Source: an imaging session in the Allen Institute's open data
# Two kinds of stillness: inhibition changes hands in the visual cortex of a resting mouse

A mouse stops running and sits in front of a film. Within seconds most inhibitory neurons in its primary visual cortex quieten, as expected. About two minutes later, with the wheel still motionless, one in six of them often switches back on. These cells become as active as they were during running, stay so for some 13 seconds, and switch off again. Meanwhile a second set of inhibitory cells, the most faithful reporters of the film, drops to its lowest level.

This exchange happened 27 times, within eight long rests, in the session described here. It is almost invisible in the animal's locomotion and in the average of all the cells, yet while it lasts the circuit follows the visual world much less well. The episodes are called "deep rest" below. The name describes a pattern of neural activity. Drowsiness is the likeliest cause, but no pupil, face or brain-wave measurement was available to confirm it.

## The circuit and the experiment

Other work divides cortical inhibition among several families. Parvalbumin (PV) cells inhibit the cell bodies of excitatory neurons and track their summed activity. Somatostatin (SST) cells inhibit dendrites and most other kinds of interneuron. VIP cells mainly inhibit SST cells (Dipoppa et al., 2018, PMC5946730). Neurogliaform cells, common in layer 1, release a slow and diffuse inhibition. Brain state shifts the balance among these families, and even among subtypes within them (Bugeon et al., 2022, PMC9279161).

In this five-month-old female mouse, the calcium indicator jGCaMP8s was targeted to all inhibitory neurons, with nothing to tell the families apart. Eight planes, each 400 µm across, were imaged 9.5 times a second at depths from 35 to 315 µm, from layer 1 to about the bottom of layer 2/3. The focus drifted during the session, so the account rests on the 420 of 552 distinct cells whose brightness changed less than twofold. Activity is given as ΔF/F, the fractional rise of fluorescence over a cell's baseline.

The session belonged to a learning study but was itself passive, with no task or reward. The head-fixed mouse watched 76 minutes of film: 26 minutes of clips shown once each, then an 81-second film 20 times in a row, then 24 more minutes of clips shown once. It ran for about 17% of the time, typically at 5 cm/s. The images themselves were not available, so nothing can be said about which visual features drove the cells.

## Running recruits nearly every cell, but four groups emerge

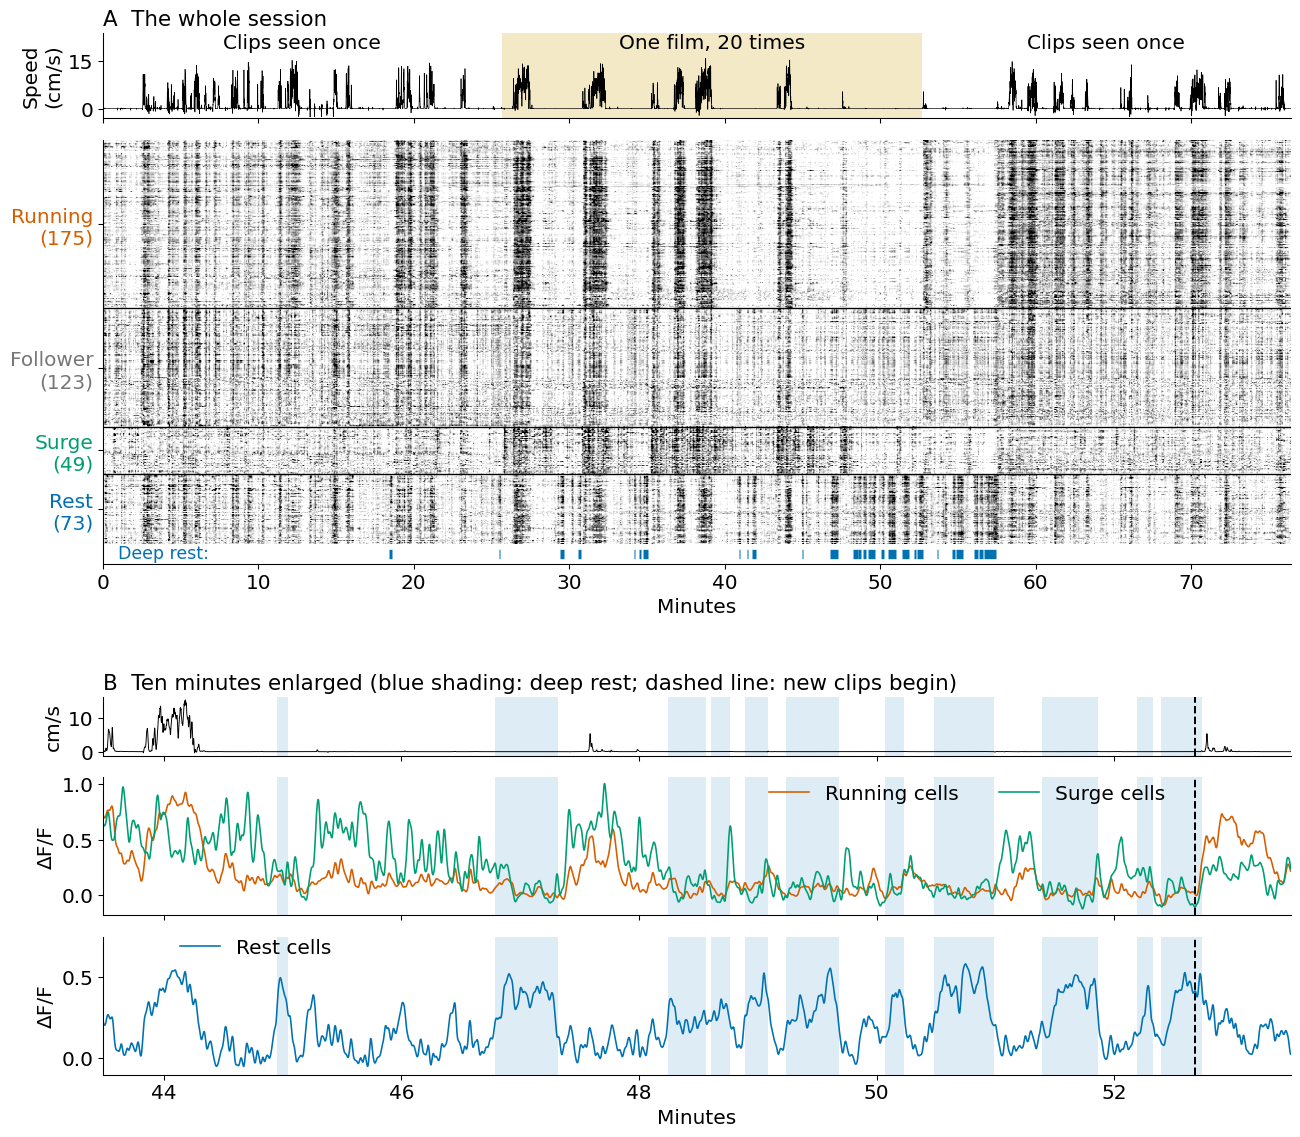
*A: running speed and the activity of all 420 cells (darker is more active), with deep rest marked underneath. B: group averages during a long, almost motionless stretch.*

Running raised the activity of 384 cells (91%) beyond chance and lowered it in only 8. With a stricter allowance for the glow of the surrounding tissue, 81% still rose. This is the standard result: during visual stimulation, locomotion activates PV, SST and VIP cells alike (Pakan et al., 2016, PMC5030095). Nearly all cells (97%) also carried a repeatable response to the film, although for a typical cell any two showings correlated at only 0.16.

Sorted by which cells rose and fell together during the once-seen clips, the population fell into four groups.

*Running cells* (175 cells, 42%) were dominated by locomotion. Their mean activity was 0.65 during running and 0.20 during ordinary stillness, here called "quiet".

*Follower cells* (123, 29%) tracked the second-to-second course of the film and were more mildly affected by running.

*Surge cells* (49, 12%) answered particular moments of the film with large swells lasting a few seconds. They were the group least tied to the wheel.

*Rest cells* (73, 17%) were the ones that came on during long stillness.

The groups are regions of a continuum, without sharp borders. They are nonetheless reproducible: sorted afresh from the repeated film alone, 86% of cells landed in the same group, with followers the likeliest to move. This suggests that each cell has its own mix of visual and state-related inputs, which holds across different footage.

## Rest cells are active in both running and deep rest

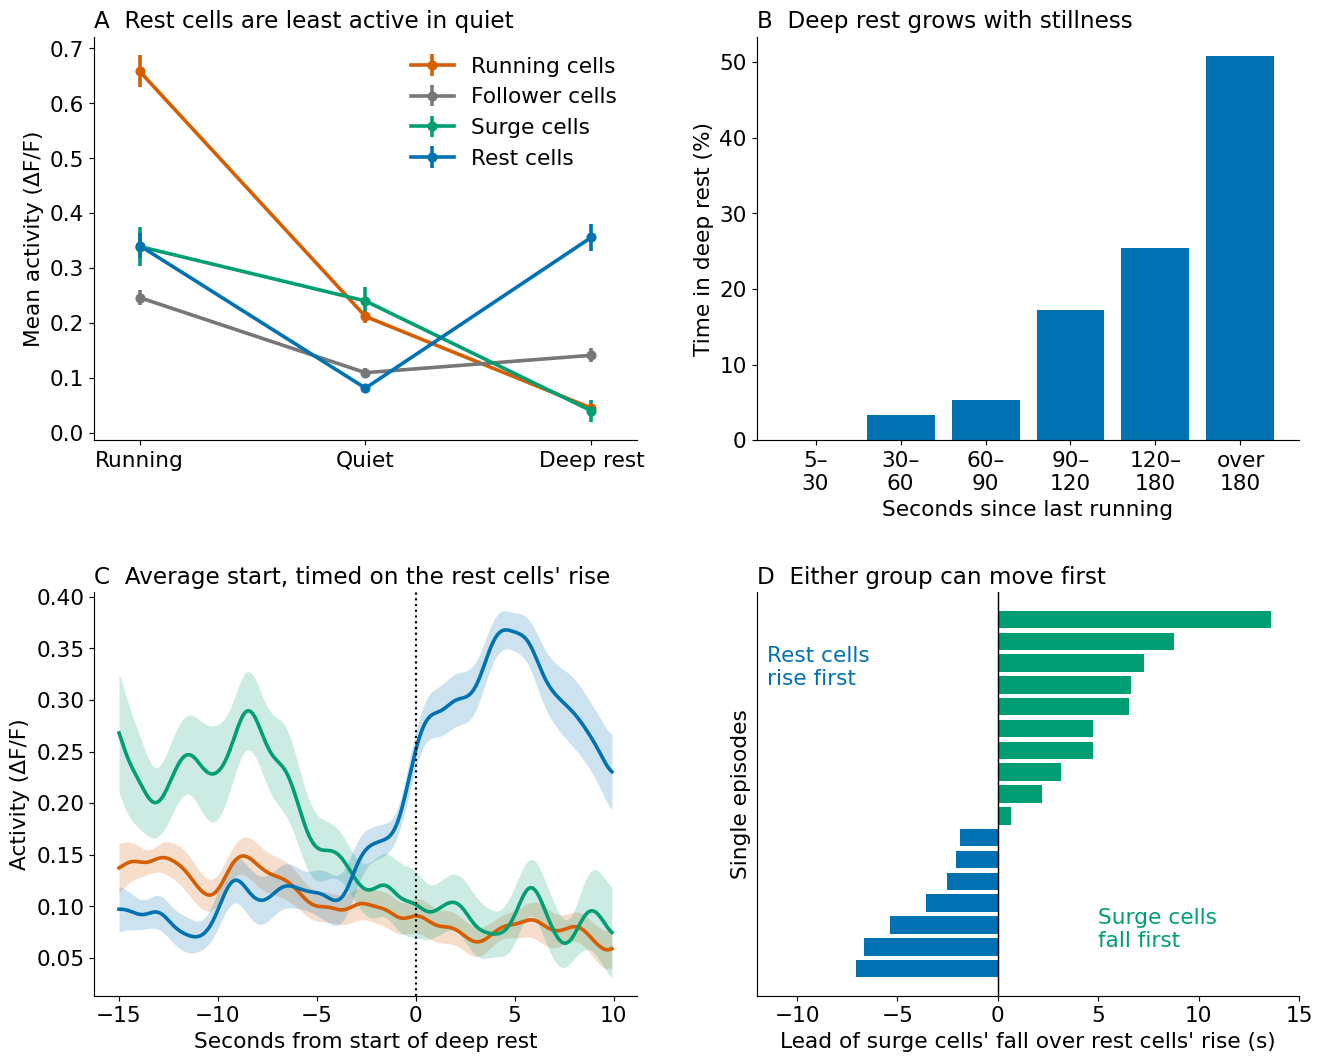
*A: mean activity of each group in three states, with standard errors across cells. B: share of time spent in deep rest. C: the start of the 17 episodes that had no other episode in the preceding 15 seconds, in the colours of A. D: which group changed first in each of those episodes.*

Deep rest is defined as at least five seconds of stillness in which rest cells were clearly more active than running cells. The 27 episodes lasted 5 to 48 seconds, with a median of 13, and together filled seven minutes.

Rest cells averaged 0.32 during running, 0.07 in quiet and 0.36 in deep rest. Their lowest activity therefore came in the middle state. Surge cells fell from 0.26 in quiet to 0.04 in deep rest, and running cells from 0.20 to 0.05. Follower cells rose slightly. Because the changes opposed each other, the mean of all cells moved only from 0.16 to 0.13.

Single cells showed the same exchange, even when the episodes were identified from other cells. Of the 73 rest cells, 69 rose significantly and none fell. Of the 49 surge cells, 40 fell. In all, deep rest activated 35% of the population and suppressed 39%, whereas running suppressed only 2%.

The rise also appears when states are defined by the wheel alone. Rest cells averaged 0.08 from 10 to 60 seconds after a run and 0.19 once 90 seconds had passed, and they rose in eight of ten long rests. An optical artefact is unlikely. In deep rest their raw brightness typically rose by 8% and that of surge cells fell by 5%, while the tissue around both brightened by only about 1%. Rest cells rose whether the drifting focus was making them brighter or dimmer.

Bugeon and colleagues found that some inhibitory subtypes prefer running and others a synchronized, oscillating state of rest, with alert stillness generally lying between the two. Rest cells do not fit that simple ordering. One explanation is that they have two sources of drive: strong visual and arousal-related excitation during running, and synchronized volleys from the local network at low arousal. In support, their shared fluctuations at 1 to 3 cycles per second, beyond those caused by the film, had 3.8 times more power in deep rest than in quiet. Those of followers and of the surrounding tissue doubled, although no distinct rhythm stood out. During running, at nearly the same mean activity, rest cells showed no such increase.

## Deep rest builds over minutes

No episode began within 38 seconds of running. Deep rest occupied about 5% of the time between 30 and 90 seconds after a run, about a quarter of the third minute, and half of the time beyond that. The last figure comes mostly from two consecutive rests, between minutes 48 and 57, which held two-thirds of all deep rest. In the first five rests that contained episodes, the first one came after 105 to 146 seconds. In the last three it came after about 40 seconds, but two of these followed only a few steps, which may not have fully roused the mouse.

Stillness alone was not enough. There were no episodes in the first 18 or the last 19 minutes, although both periods included rests of more than two minutes. Deep rest filled 7 to 8% of the first fifteen showings of the repeated film and 47% of the last five. Episodes were not significantly tied to any particular moment of that film.

When new clips finally replaced it, the episode then in progress ended within four seconds. The mouse took its first steps in five minutes, and running cells leapt from about zero to 0.56. It is tempting to read this as boredom broken by novelty, but it happened only once. Deep rest returned a minute later, and eight of the 27 episodes occurred during once-seen clips. Repetition was thus not required.

A slow decline in neuromodulation is a likely mechanism, though none was measured here. Cholinergic axons in cortex sustain their activity during locomotion, and noradrenergic axons accompany brief arousals (Reimer et al., 2016, PMC5105162). Most returns from deep rest were covert: only five of the 27 episodes ended with a detectable twitch of the wheel.

## Surge cells and rest cells trade places in no fixed order

The handover was spread over several seconds. In the average timed on the rest cells' rise, surge cells were halfway through their fall about 4.5 seconds before rest cells were halfway up. But this is not a fixed sequence: timed on the surge cells' fall, the order reversed. Surge cells moved first in only 10 of the 17 isolated episodes, and were anywhere from 14 seconds ahead to 7 seconds behind. Over all the stillness of the repeated film, they led by just one to two seconds. At the end of an episode, surge cells recovered within about a second of the rest cells' decline, too close to establish which came first.

An attractive reading is that surge cells hold rest cells down and then release them. The two group averages were indeed opposed during stillness, with a correlation of −0.51 once the film response was removed. But the evidence for a direct link is weak. Away from the episodes that correlation shrank to −0.18, and for fluctuations faster than a few seconds it vanished (0.05).

A shared slow cause would explain such loose coupling, although common excitation could be masking direct inhibition. As a guess, a falling arousal signal withdraws support from surge and running cells and also lets the network tip into the synchronized activity that drives rest cells. In anaesthetized mice, stimulating the cholinergic basal forebrain recruits different interneurons at different levels of cortical activation (Alitto and Dan, 2013, PMC3540901).

## The film still arrives in deep rest, but it is blurred

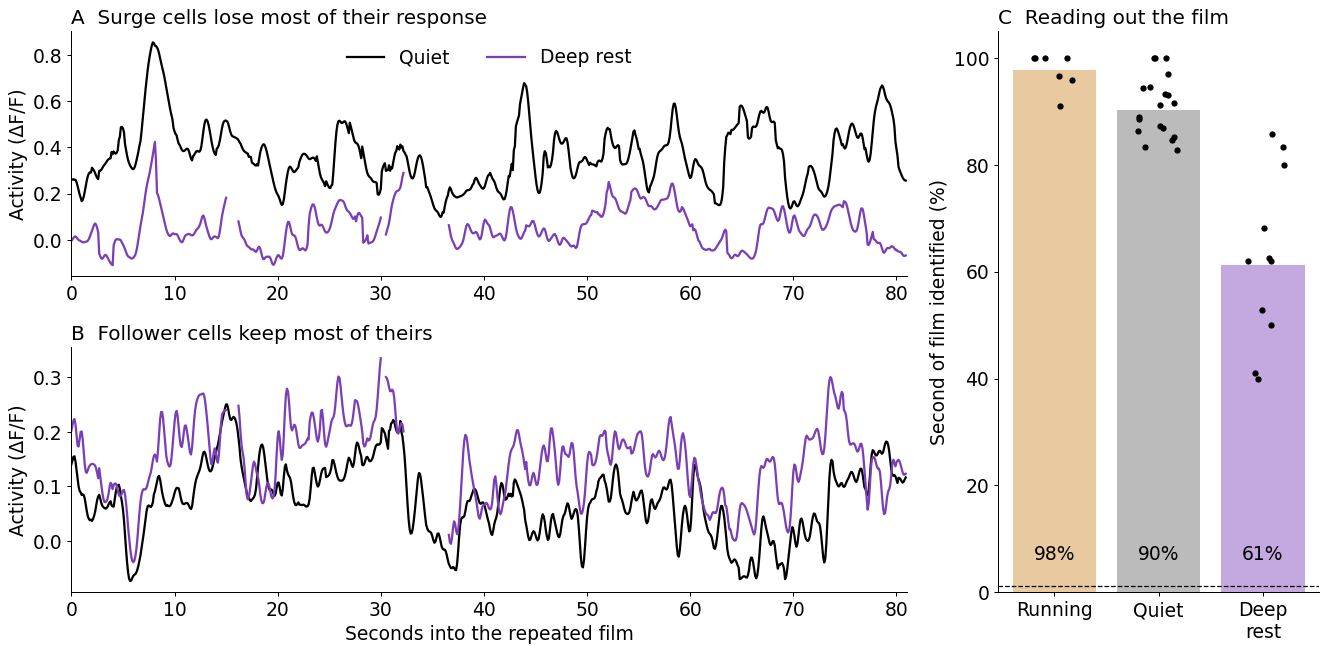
*A, B: group responses to the repeated film in quiet and in deep rest; gaps mark moments with too little deep rest to average. C: how often population activity identified the correct second of the film. Dots are single showings and the dashed line is chance.*

The inhibitory population carried a precise record of the film. From one second of its activity, a readout trained on the other showings could pick the correct second out of 81 in 98% of cases during running and 90% in quiet. Chance is about 1%. In deep rest, accuracy fell to 61%. The surrounding tissue showed a similar fall, but the cells' result survived subtracting its signal in full.

The step between the two kinds of stillness was therefore much larger than the step between running and quiet, although running was close to the ceiling. Slow drift or fatigue cannot explain it, because deep rest was worse than quiet within each of the 11 showings that contained enough of both. Nor can the content of the film: the same moments were identified 92% of the time in quiet.

The loss was uneven. Surge cells and running cells kept only about 40% of their film-locked modulation, whereas follower cells kept 60 to 75%. Rest cells, although about five times as active as in quiet, followed the film no more strongly. Every group became a poorer guide to the screen: with sets of 40 cells, the readout fell from 69% to 18% for surge cells, from 54% to 22% for followers and from 44% to 21% for rest cells. Running had a different profile. It amplified the film-locked modulation of running cells, followers and rest cells about 1.4- to 1.5-fold, and changed that of surge cells little.

The followers' surviving response argues against the eyes simply being shut, although a drooping lid, a smaller pupil or a shift of gaze could contribute. A plausible account is that followers receive fairly direct visual drive, which persists at low arousal, whereas surge cells depend on amplification within the cortex, which does not.

## Surge cells are the best reporters of the film, and favour one film

Surge cells were the most reliable group. Their responses correlated at 0.27 between showings, against 0.20 for followers, 0.13 for running cells and 0.12 for rest cells. Over all states, sets of 45 surge cells identified the second of film 65% of the time, compared with 41 to 55% for equally large sets from the other groups. Their time course was also distinctive. During still showings, the average responses of followers and running cells resembled each other (correlation 0.74), but that of surge cells resembled neither closely (0.35 and 0.30).

Unexpectedly, surge cells had twice the ΔF/F during the repeated film that they had during the once-seen clips: 0.54 against 0.27 while the mouse ran, and 0.40 against 0.21 in the first minute of stillness. During running, 43 of the 49 were more active in the repeated film than in both the block before it and the block after it. Followers showed no such preference, averaging 0.24 during running in both kinds of film.

This might look like inhibition growing with familiarity. However, surge cells had already reached 0.40 in the first 40 seconds of the very first showing, before anything had been repeated that day. Whether the mouse had seen the film on earlier days is unknown, but more probably it contains features that suit these cells especially well. If so, the choice of footage can double the signal of one inhibitory group while leaving its neighbours almost unchanged.

## The groups differ in depth but mingle sideways

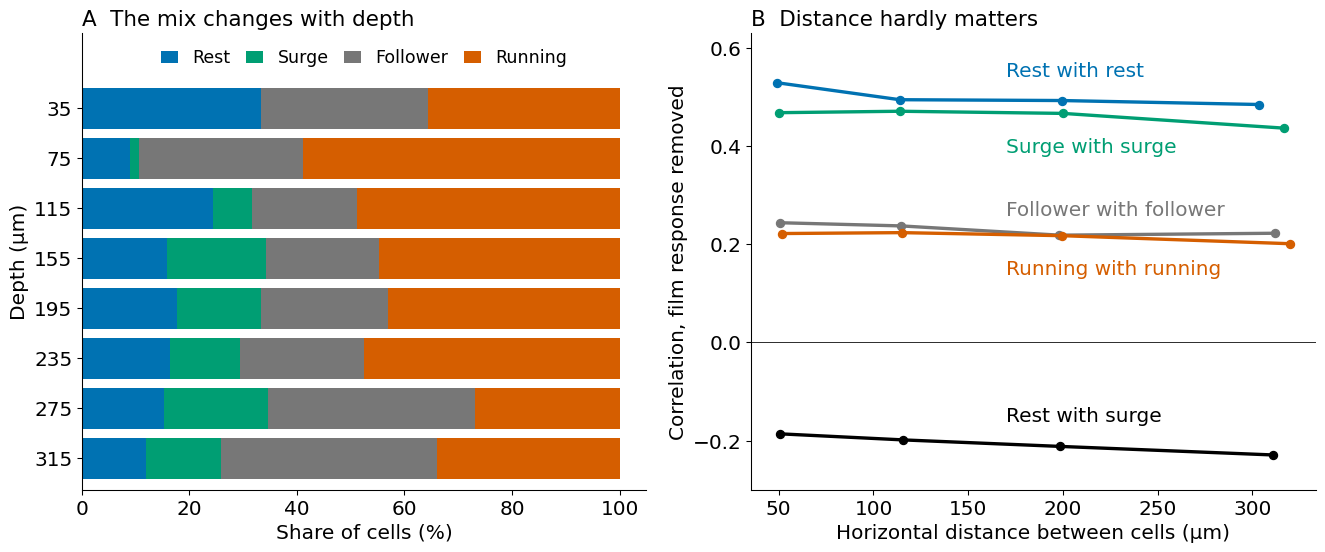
*A: the share of each group at each depth. B: correlation between pairs of cells in different planes, during the 12 showings with almost no running.*

Surge cells were all but absent near the surface. They made up 1 of the 101 cells at 35 and 75 µm, but 13 to 19% of cells in every plane from 155 µm down. Rest cells occurred at every depth and were most common in the top plane, where they were a third of the cells (15 of 45), against 15% elsewhere. Running cells peaked at 75 µm (59%), and followers in the two deepest planes (38 to 40%).

Horizontally there was almost no order. Neighbours were no more likely to share a group than distant cells. With the film response removed, two rest cells correlated at 0.53 when less than 75 µm apart and at 0.48 when more than 250 µm apart. For two surge cells the values were 0.47 and 0.44. A rest cell and a surge cell were opposed, at about −0.2, at every distance. Similarity of film responses was equally flat, about 0.11 both near and far.

A cell's group therefore says much more about its activity than its position does. Deep rest engulfs at least the whole 400 µm field, as expected if a widespread signal acts on intermingled cells with different receptors and inputs.

## What the cells might be

The identities are guesses. Surge cells resemble SST cells in their absence from layer 1 and their strong, slow visual responses. Running cells probably include many VIP cells and arousal-driven layer 1 cells. The deeper followers behave as PV cells would if they tracked local excitation.

Rest cells are probably a mixture, since PV cells are essentially absent from layer 1. Bugeon and colleagues found that PV basket cells and one neurogliaform subtype were most active in synchronized states, and putative neurogliaform cells fire strongly just after the silent phases of slow-wave sleep (Machold et al., 2023, PMC10581691).

What this one session in one mouse shows is that a motionless animal's visual cortex can alternate between two inhibitory regimes, with similar average calcium signals but different active cells. If the guessed identities are right, each episode takes away visually selective inhibition of dendrites and substitutes a broader, more synchronous inhibition that says less about the screen.

